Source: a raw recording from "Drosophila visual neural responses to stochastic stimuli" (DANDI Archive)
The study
The authors image motion-detection neurons in the optic lobe of living fruit flies by two-photon microscopy during visual stimulation. They alter ion channel expression in single cell types to ask how input timing affects the speed tuning of the direction-selective T4 (light-edge) and T5 (dark-edge) cells.

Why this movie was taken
It is one recording of many, collected to compare manipulated flies with controls. By its label this female is a genetic control: CT1 driver, no manipulation. T4 and T5 carry GCaMP6f, brighter when calcium rises (930 nm excitation). Left: fluorescence, fixed contrast. Right: dF/F against each pixel's 25th percentile in this clip, from -32.9% (black) to +424.7% (white), so zero is dark grey. It covers 0 to 59.69 s, the first 780 of 12762 raw frames, 4 averaged per movie frame (about 0.31 s, taking 13 Hz as correct; the series header says 3 Hz). Already motion-corrected, so black margins and jumps can occur; bleaching uncorrected. Horizontal stripes or uniform flicker are probably stray stimulus light. The session included random gratings, but stimulus type and times in this clip are not stored. Scale and orientation unknown; no structures labelled. The clip was not chosen for its content and may be uneventful.

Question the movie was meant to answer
Does fluorescence in T4 and T5 neurons of this control fly change during the clip, and if so where, when and how strongly?

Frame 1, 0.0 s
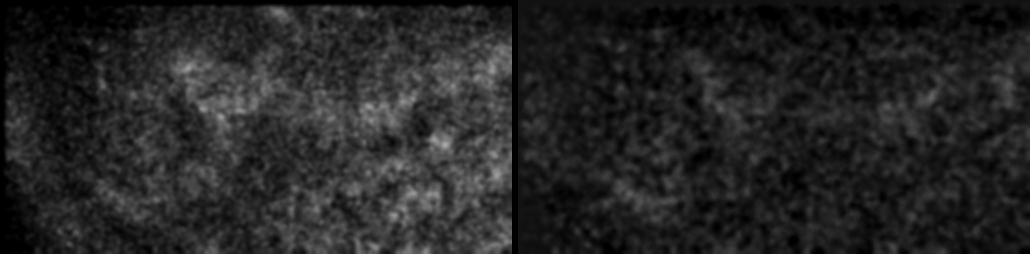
The neurons in view are T4 and T5, the first direction-selective cells of the fly's motion pathway. From other work, T4 dendrites in medulla layer 10 gather light-edge signals and T5 dendrites in lobula layer 1 gather dark-edge signals. Each cell compares inputs from neighbouring points of the eye that arrive with different delays, so it depolarises most when motion runs in its preferred direction. Axons of both types end in the four lobula plate layers, one per cardinal direction. CT1, a wide-field GABAergic cell, contacts T4 and T5 dendrites on their null side [PMC7069908] and probably helps sharpen this comparison; here it carries only its driver, so the circuit should work normally. GCaMP6f reports the calcium that follows depolarisation, smoothed over a few hundred milliseconds.

For now most of the population is close to rest, but some neurites are already weakly active. Resting GCaMP faintly outlines curved bands and patches of neuropil, probably bundled dendrites or axon terminals, but no single cell can be resolved. The bent band at upper left and the patch at lower left stand about 40-60% above baseline when averaged over their whole area. That is too much for photon noise and too local for bleaching, so weak calcium activity is the likelier reading. Moving gratings should drive patches or layers well above this level.

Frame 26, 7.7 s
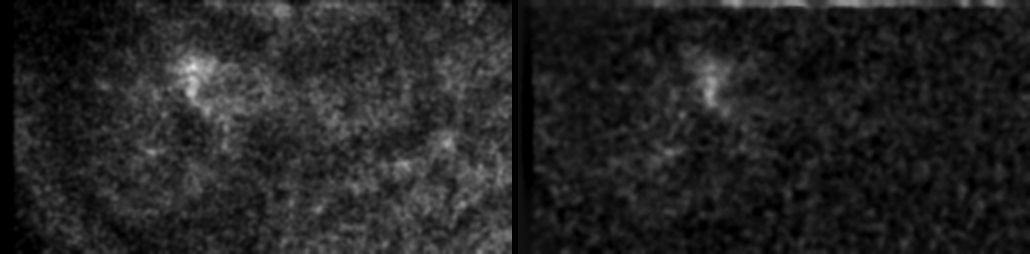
A local group of T4/T5 neurites has taken up calcium again, after an early response and several seconds of quiet. The first response came within 0.3 s of the start: the bent band and its bend rose to about 150% dF/F on average, with brighter spots near 300%, together with the lower-left neurites, the far-left strip and neurites toward the right edge. The left-hand groups fell quickly and were low by about 1.5 s; the right-hand neuropil decayed more slowly, and a weak glow on the band at 2.5-3.1 s was the last activity. The population then stayed near baseline from about 4 to 6.8 s.

The bent band began to rise at 7.1 s and by 7.7 s held spots of about 200-260%, with a weaker rise in the neuropil below and to its left. Onset over about 0.6 s suits depolarisation reported by GCaMP6f. A focus shift is less likely, because the resting neuropil on the right stays near baseline.

Such confinement would fit motion in the preferred direction of one T4/T5 subtype, or a stimulus reaching only the matching part of the retinotopic map. Without stimulus times, neither can be chosen, nor can T4 be told from T5. The opening burst engaged several distant groups at once, so it was probably driven from outside, but the clip shows only its last moments.

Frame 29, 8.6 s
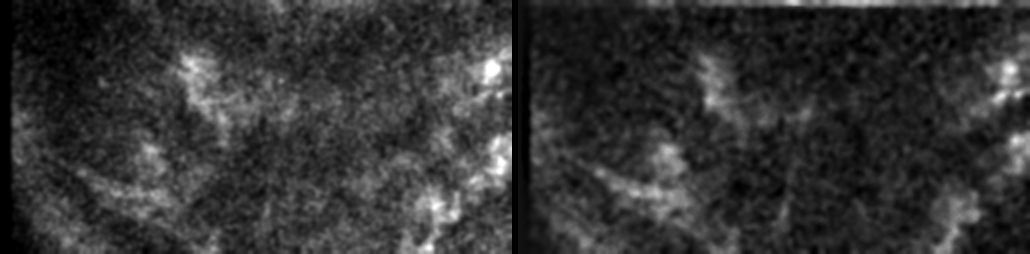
More T4/T5 neurites are being recruited, one group after another. The bent band peaked around 8.0-8.3 s and was weakening by 8.6 s. A compact patch below it rose by 8.0 s, followed by a streak of neurites beside that patch at 8.3 s. Neuropil along the right side was silent until 8.0 s, appeared at 8.3 s and by 8.6 s was the strongest signal, roughly 300-400% dF/F at its brightest spots. A faint thin process between the two regions is probably a connecting neurite.

Signals cross a single fly neuron in milliseconds, so lags of 0.3 s or more suggest that different cells were driven at different times. An edge crossing the retinotopic map could do this, as could a change in motion direction that engages other subtypes. The band stays in place, which argues against sideways movement, though a focus change could add to the newly visible streaks. The confinement noted at 7.7 s was only the start of a wider response.

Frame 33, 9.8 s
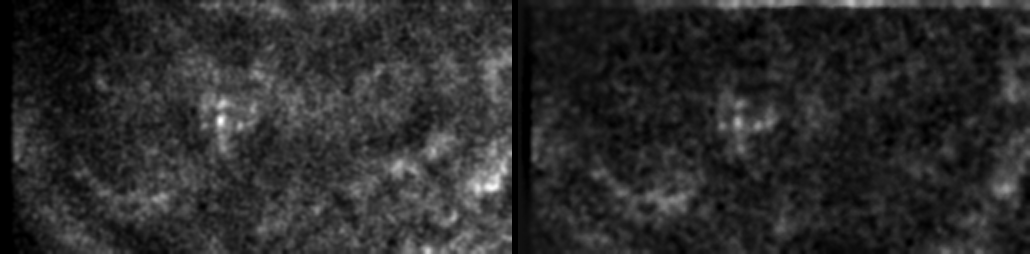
Calcium is falling across most of the T4/T5 population, while the remaining activity shifts along the neuropil. On the right, the upper group peaked at 8.6 s and the lower group at 8.9 s, when its brightest spots touched the top of the dF/F scale. By 9.2 s the upper group had lost about a third of its signal while the lower one had barely changed, and the last clear signal, at 9.8 s, lies farther down the same strip. The bent band shows a similar order: its upper limb was strongest at 8.0-8.6 s, the bend peaked at 9.2 s, and at 9.5-9.8 s mainly a small spotted cluster around the bend remained. The streak of neurites at lower left weakened more gradually.

This progression strengthens the idea of a stimulus feature crossing the retinotopic map, exciting neighbouring cells in turn, though focus drift could contribute. The decline over about a second probably combines weakening drive with calcium clearance and GCaMP6f's own decay. The thin process is no longer distinct, so whether it links the two regions remains unproven.

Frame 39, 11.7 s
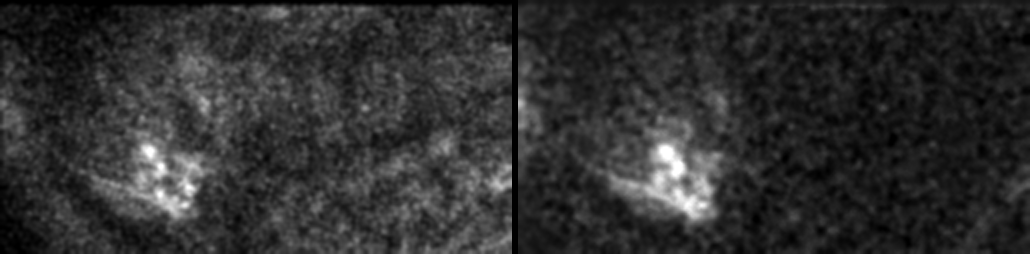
T4/T5 activity has gone through a complete pause and started again in a different place. The cluster at the bend and the lower-left streak lost most of their calcium by 10.2 s. The right-hand neurites faded by about 10.5 s, and at 10.8 s the whole population was near baseline. That quick return shows that the first drive had ended and calcium was cleared.

A weak signal appeared in the lower-left neurites at 11.4 s, and by 11.7 s their brightest spots had reached the top of the dF/F scale, above roughly 400%. The spots, perhaps clustered terminals or dendritic tufts, lie beside a lit strand that is probably a neurite bundle. A small patch at the far left edge also rose.

This time the lower-left group leads, while the bend responds only weakly and most of the right side stays quiet. A new stimulus position or direction could cause this. Focus change may contribute, but such a steep, local rise favours real calcium entry.

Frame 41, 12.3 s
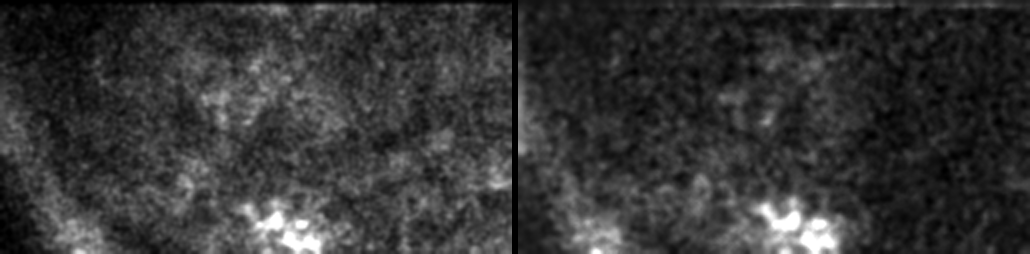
The T4/T5 response is moving through the neuropil, with new cells taking up calcium as their neighbours lose it. The lower-left group was already dimming at 12.0 s, when its brightest spot lay nearer the bend's side and finer neurites were lighting beyond it. By 12.3 s that group was much weaker, and a neighbouring cluster at the bottom edge had reached the top of the dF/F scale. Meanwhile the far-left patch brightened, then its activity passed down a curved strip to the lower-left corner. A third, weaker group lit at the bend by 12.0 s, and by 12.3 s its activity had moved inward, toward mid-field.

Resting neuropil on the right stayed in place, so sideways tissue movement cannot explain this, though focus change may add to the abrupt fading. Near-simultaneous progression of three groups best fits a moving feature sweeping over several retinotopic maps, perhaps a dendritic layer beside lobula plate layers. A uniform background, probably stray stimulus light, also grew brighter from 11.4 s, so the feature may be a light edge. This strengthens the earlier idea of sequential recruitment, but without stimulus records it remains an inference.

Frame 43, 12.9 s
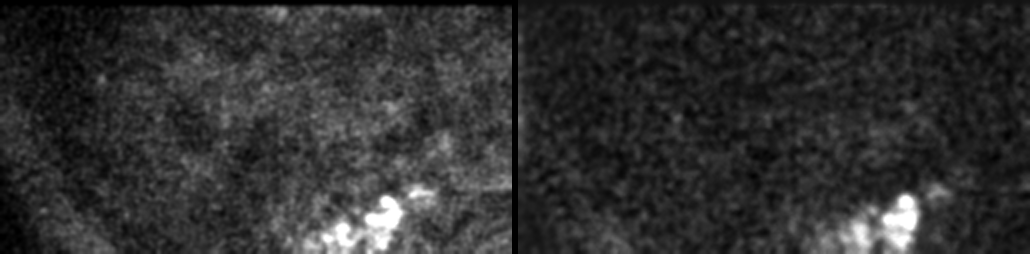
The wave of T4/T5 activity keeps travelling along the lower strip toward the right-hand neuropil, advancing by a similar step every 0.3 s. Its spots show handover between fixed structures: spots saturated at 12.3 s remained in place but fell to roughly 240-330% at 12.6 s and near 110% at 12.9 s, while a weak spot ahead of the main mass at 12.6 s had become one of the strongest by 12.9 s. An elongated neurite beyond it is now starting to light.

This is better evidence against tissue movement than before, and makes focus drift a less likely main cause. Each spot, perhaps the dendrites or terminals of one or a few columns, seems to be driven only briefly, as expected if a moving feature crosses neighbouring receptive fields. Signals lost within about 0.6 s show fast clearance of calcium.

The far-left strip faded over the same steps; its activity either ended or passed out of view at the lower-left corner. The weaker upper group kept pace with the main wave, reaching mid-field at about 165% by 12.6 s and then fading. One front therefore seems to cross both groups together.

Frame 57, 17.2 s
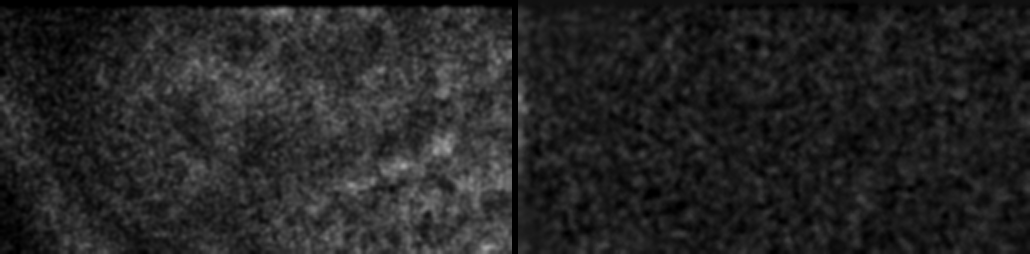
The T4/T5 population has returned to rest, as the travelling response died out at the front of its path. The neurite that was only starting to light at 12.9 s rose to about 400% dF/F at 13.2 s, as strong as those before it, while the formerly saturated spots behind it were falling. By 13.5 s those spots had lost most of their calcium, and this neurite, already fading at about 250-300%, was the strongest signal left. This last handover, in the same direction, supports sequential drive, since a common shutdown should have dimmed both together.

By 14.2 s this neurite was close to baseline, and no group rises above noise through 17.2 s. The resting neuropil, including the faint beaded strand on the right, stays visible in about the same place, so loss of focus is unlikely to explain the silence. Probably the moving feature left the imaged receptive fields, or stopped. The uniform background stayed brighter than before the response, so the screen was probably lit but still. The quiet also suggests little spontaneous calcium activity in these cells, though stimulus times are needed to confirm that.

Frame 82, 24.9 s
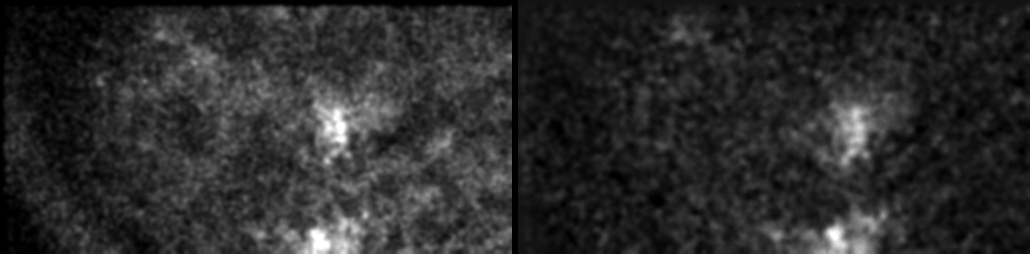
The T4/T5 population stayed at rest until 23.1 s, almost nine seconds of silence, then took up calcium again in a sweep. At 23.4 s a small group lit at the outer left rim of the rounded neuropil. By 23.7 s an arc along this rim, outside the bent band, was strongly active, with a spot near 350%. The bent band itself followed at 24.0 s, together with neurites below it. Activity then passed to the bottom edge at 24.3 s and to mid-field at 24.6 s, and by 24.9 s mid-field and bottom-edge clusters were both strong, the latter near the top of the dF/F scale.

This is continuous movement from the left rim toward the right-hand neuropil, in upper and lower parts together, as in the wave at 11.7-13.5 s. The rim led here, whereas the bent band led at 7.7 s, so these are different responses. The long quiet and abrupt restart favour external drive over spontaneous firing.

The uniform background, probably stray stimulus light, began to dim at about 22 s and kept dimming through the sweep, whereas it brightened at 11.4-12 s, so this may be a dark edge. The far-left strip, active then, stays silent now, as T4 dendrites would if only light edges drive them.

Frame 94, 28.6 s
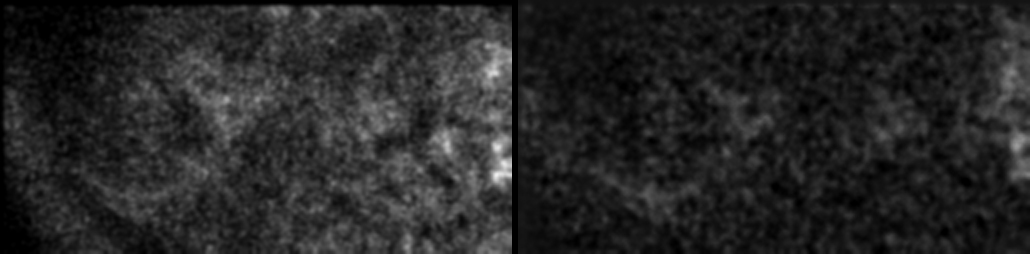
The T4/T5 population finished one travelling response, rested for about a second, and then began another elsewhere. At 25.2 s both fronts had moved toward the right, and by 25.5 s the mid-field and bottom-edge clusters had lost most of their calcium, while a spot beside the right-hand neuropil stood at very roughly 300% dF/F. This repeats the direction of the handover at 12.3-13.5 s. That spot had lost more than half its signal by 25.8 s, and apart from a faint glow on the bent band at 26.2 s, all groups were quiet by 26.8-27.1 s.

From 27.7 s neurites at the far right edge lit up, reaching about 200% at 28.0 s, with weaker rises in a patch beside them and on the bent band. At 28.6 s the right-edge signal was still present along both its upper and lower parts, while on the left weak activity was passing from the band's upper limb to the bend and a lower-left strip. The spots stayed in place, so a shift in focus or position is an unlikely main cause.

This slower, weaker response on the same groups resembles that of 7.7-9.8 s more than the sweeps. It may be driven by motion in another direction, but stimulus times are needed.

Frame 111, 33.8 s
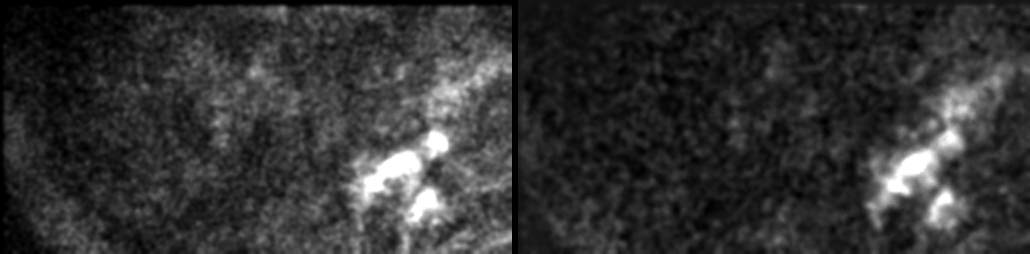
The T4/T5 population built up the right-edge response, let it fade, and then began a much stronger one that entered from the same edge. Right-edge calcium was not just persisting but rising, to spots near 350-390% dF/F at 29.5-29.8 s, and it spread inward to neighbouring neurites. Weak activity lingered at the bend, the lower left and the far-left strip. By 31.4-32.0 s the right side was near baseline, but one mid-field spot stayed lit for about four seconds, from 29.2 to 33.2 s, and was brightest at 32.6 s. Around 32.6 s a cluster near the bottom of the right-hand neuropil and the lower-left corner also rose to about 200-250%.

At 33.5 s the upper end of an oblique strip at the right edge and the resting bead jumped to roughly 350-400%, while the bottom cluster was little changed. By 33.8 s the strip's lower, inner part saturated the scale (above roughly 400%), its upper end was already dimming, and the bottom cluster had joined.

The strip was therefore recruited from the right edge inward. This fast onset differs from the slow, scattered activity before it, so a new stimulus motion probably began. Fine strands visible from 32.3 s suggest some focus change, but such a large rise probably reflects calcium entry.

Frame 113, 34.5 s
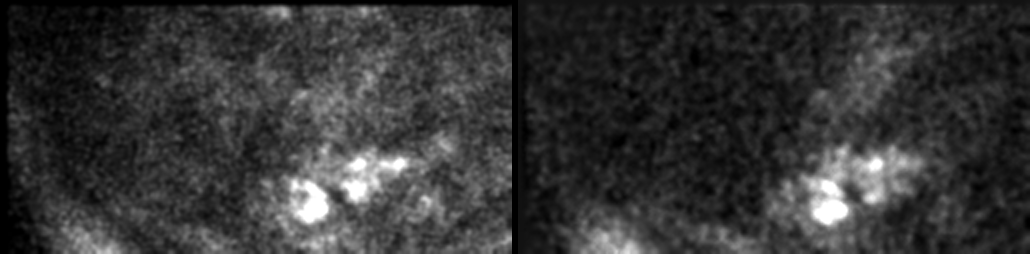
The T4/T5 response is travelling inward from the right-hand neuropil toward mid-field, by handover between neighbouring neurites. The bottom cluster and the strip's upper end dimmed first, by 34.2 s, as calcium concentrated at the strip's lower end and weaker spots appeared ahead of it. By 34.5 s those spots had saturated the dF/F scale (above roughly 400%), while spots behind stayed in place but faded, which argues against sideways tissue movement. This continues the inward recruitment that began at the right edge at 33.5 s.

A broad, weaker streak rose above the main strip, farther inward at 34.5 s than at 34.2 s, and the lower-left corner brightened, so other cell groups are active in parallel.

The waves at 12.3-13.5 s and 24.9-25.5 s ran the opposite way through roughly this region. A reversed stimulus direction is the likely cause. Both orders in one place would fit dendrites of mixed subtypes, as medulla layer 10 and lobula layer 1 contain, or adjacent lobula plate layers not resolved here.

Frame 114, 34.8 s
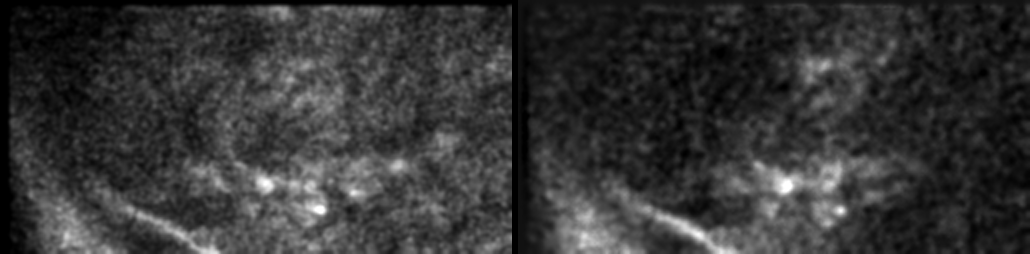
The T4/T5 wave has taken another step toward mid-field, and it is now weaker and more spread out. Spots that were saturated at 34.5 s have fallen to roughly 150-290% dF/F within 0.3 s, still in place. Meanwhile a site ahead of them, below 200% before, has become the strongest of the group, at about 400%. This is handover between neighbouring neurites, so brief drive to each column still fits better than tissue movement.

Two other groups shift the same way: the diffuse response above the strip lies farther inward, and activity at the lower-left corner now extends up the curved strip along the far-left edge. At 12.0-12.3 s that strip was recruited downward, so its order has reversed too. This supports a reversed stimulus direction crossing several retinotopic maps together, though stimulus times are needed.

A thin strand beside the corner is also newly bright, probably a neurite bundle carrying calcium; its sudden sharpness could partly reflect a focus change.

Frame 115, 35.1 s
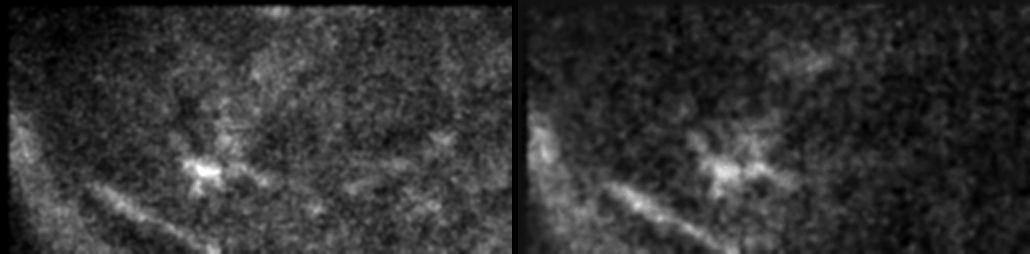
The T4/T5 wave has moved on another step past mid-field toward the bend, again by handover between fixed neurites. The spot that led at 34.8 s has lost most of its calcium, and a small branched cluster ahead of it, faint before, is now strongest, at very roughly 300-350% dF/F. A short neurite between them strengthened without moving, and the resting beads on the right also stayed put, so tissue displacement remains unlikely. Behind the front, the right-hand neuropil is almost back to baseline, showing clearance within a few tenths of a second.

The other groups keep pace. The response above the strip has weakened, with diffuse signal appearing just above the new cluster. At the far left, calcium has strengthened higher up the curved strip while the corner dims. The thin strand persists in place, but its brightest part has shifted toward its upper end, so sequential recruitment along a bundle of several cells' neurites now seems likelier than a momentary focus change. One moving feature probably drives all these groups together.

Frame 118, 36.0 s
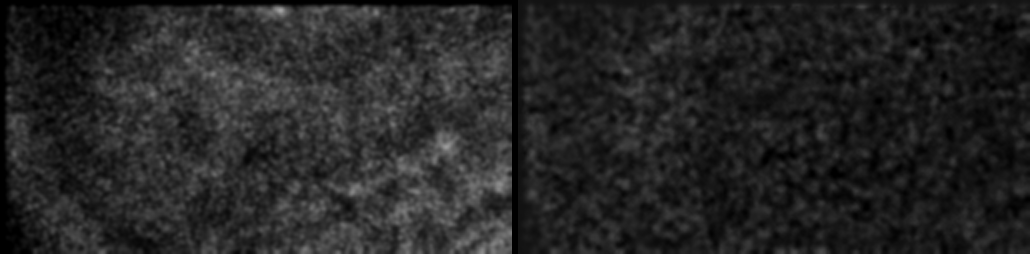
The T4/T5 wave has reached the outer left rim of the rounded neuropil, beyond the bent band, weakened and died out, returning the population to rest within about a second. By 35.4 s the branched cluster had lost more than half of its signal, while patchy activity, very roughly 200% dF/F at its brightest spots, formed an arc along the rim; the bent band itself rose only slightly. By 35.7 s a dim remnant was left on the same rim where the opposite wave began at 23.4-23.7 s, and by 36.0 s nothing rose above noise. The moving feature probably left the imaged receptive fields, or the stimulus ended.

The far-left strip faded over the same interval, in keeping with shared drive. The thin strand dimmed too, losing more than half of its signal in 0.3 s, about as fast as the branched cluster. Its loss therefore needs no focus change, and sequential recruitment along the strand remains the simpler reading. Resting beads on the right persist, so focus loss cannot explain the general silence.

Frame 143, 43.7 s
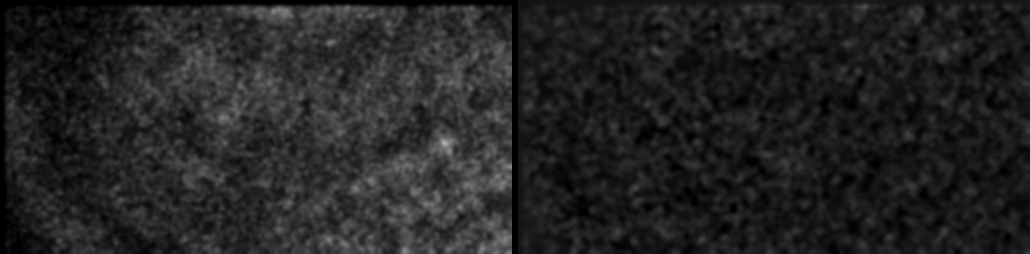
The T4/T5 population stayed at rest, with no group rising above noise at any moment from 36.0 to 43.7 s. Isolated specks at 37.2 and 42.5 s do not persist and match the general mottling. The bright bead and surrounding neuropil on the right remain visible at 43.7 s, though fainter at 42.5 s, so the cells are still in view and lasting focus loss cannot explain the silence.

This is the second silence of roughly eight seconds, after that of 14.5-22.5 s, and strengthens the view that these cells have little spontaneous calcium activity and that the waves are driven from outside. The uniform background, probably stray stimulus light, was as bright as during the earlier silence, so the screen was probably lit but still. A steady bright field would not be expected to drive these motion detectors. Motion outside the imaged receptive fields or in non-preferred directions would look alike here.

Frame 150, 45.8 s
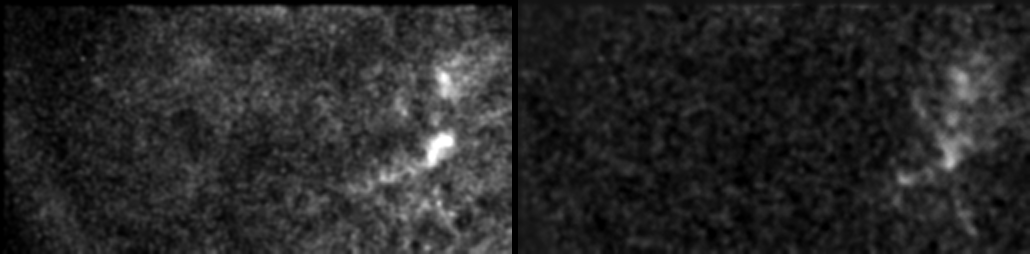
The T4/T5 population has ended its second long silence, and calcium is rising in neurites of the right-hand neuropil. The quiet lasted until 45.2 s, about nine seconds. At 45.5 s the resting bead brightened, with a weak, diffuse rise between it and the right edge. By 45.8 s calcium had risen in neurites around and inward of the bead: a cluster above it, an oblique strand running toward mid-field, and a finer branch below, at very roughly 200-300% dF/F in the strongest spots.

The bead stayed in place, so tissue movement is unlikely, though the sharper fine strands may include some focus change. The bead looks brightest partly because its resting fluorescence is already high; relative to baseline, its neighbours rise about as much.

The bent band and far-left strip remain silent, so drive is again local. The inward spread could begin another wave like that of 33.8-35.7 s, but one 0.3 s step cannot establish direction. External motion after a pause remains the likeliest cause.

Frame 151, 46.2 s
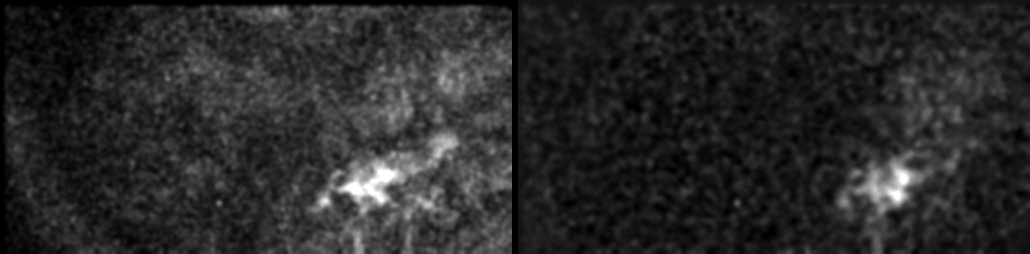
The T4/T5 response has become an inward-travelling wave, handed from neurites around the resting bead to a cluster nearer mid-field. Two spots below 200% dF/F at 45.8 s now saturate the scale (above roughly 400%) at essentially the same places, while the previously strongest neurites around the bead have lost half or more of their signal within 0.3 s. Weaker activity already extends ahead of the new cluster. This settles the direction left open in my last note and, because the spots rise and fall nearly in place, tissue movement is not the main cause.

The group above the bead has also dimmed, leaving diffuse, weak signal spread farther inward, so a second set of neurites probably shares the drive. Short strands below the cluster are newly visible; they may be its neurites filling with calcium, though slight focus change could contribute.

The order matches 33.5-34.8 s, about 12 s earlier, suggesting similar motion crossed the same receptive fields again. Unlike then, the far-left strip remains silent, and the uniform background is slowly dimming instead of brightening. A dark edge that drives T5 but not T4 could explain both.

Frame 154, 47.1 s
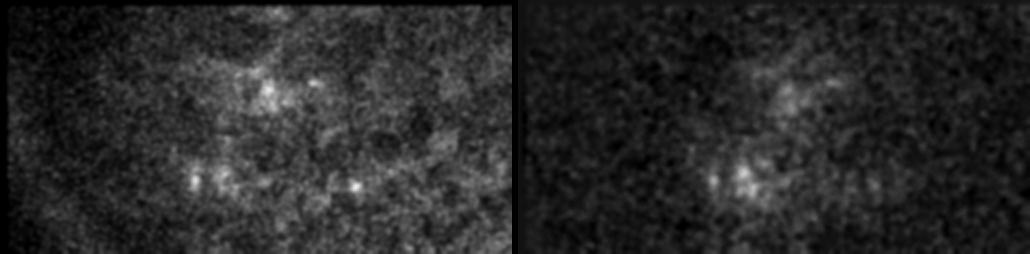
The T4/T5 wave has passed mid-field, moving inward as calcium is handed between neighbouring neurites, but with uneven strength. At 46.5 s it peaked in two spots that saturated the dF/F scale, one at a site only weakly active at 46.2 s. Both fell steeply by 46.8 s, leaving a dim, spread-out strip with weak activity ahead of it. By 47.1 s that forward site had become a cluster of roughly 200-300% dF/F, while the neurites behind were almost at baseline. A spot with high resting fluorescence stayed in place as its dF/F collapsed, which argues against tissue displacement.

The diffuse upper group moved inward in step and condensed into a compact patch, strengthening the case for shared drive from one moving feature. The dip at 46.8 s may reflect cells less responsive to the stimulus or a brief focus change, since fine strands appeared then. The far-left strip is still silent, so the match to the wave at 33.8-35.7 s remains partial.

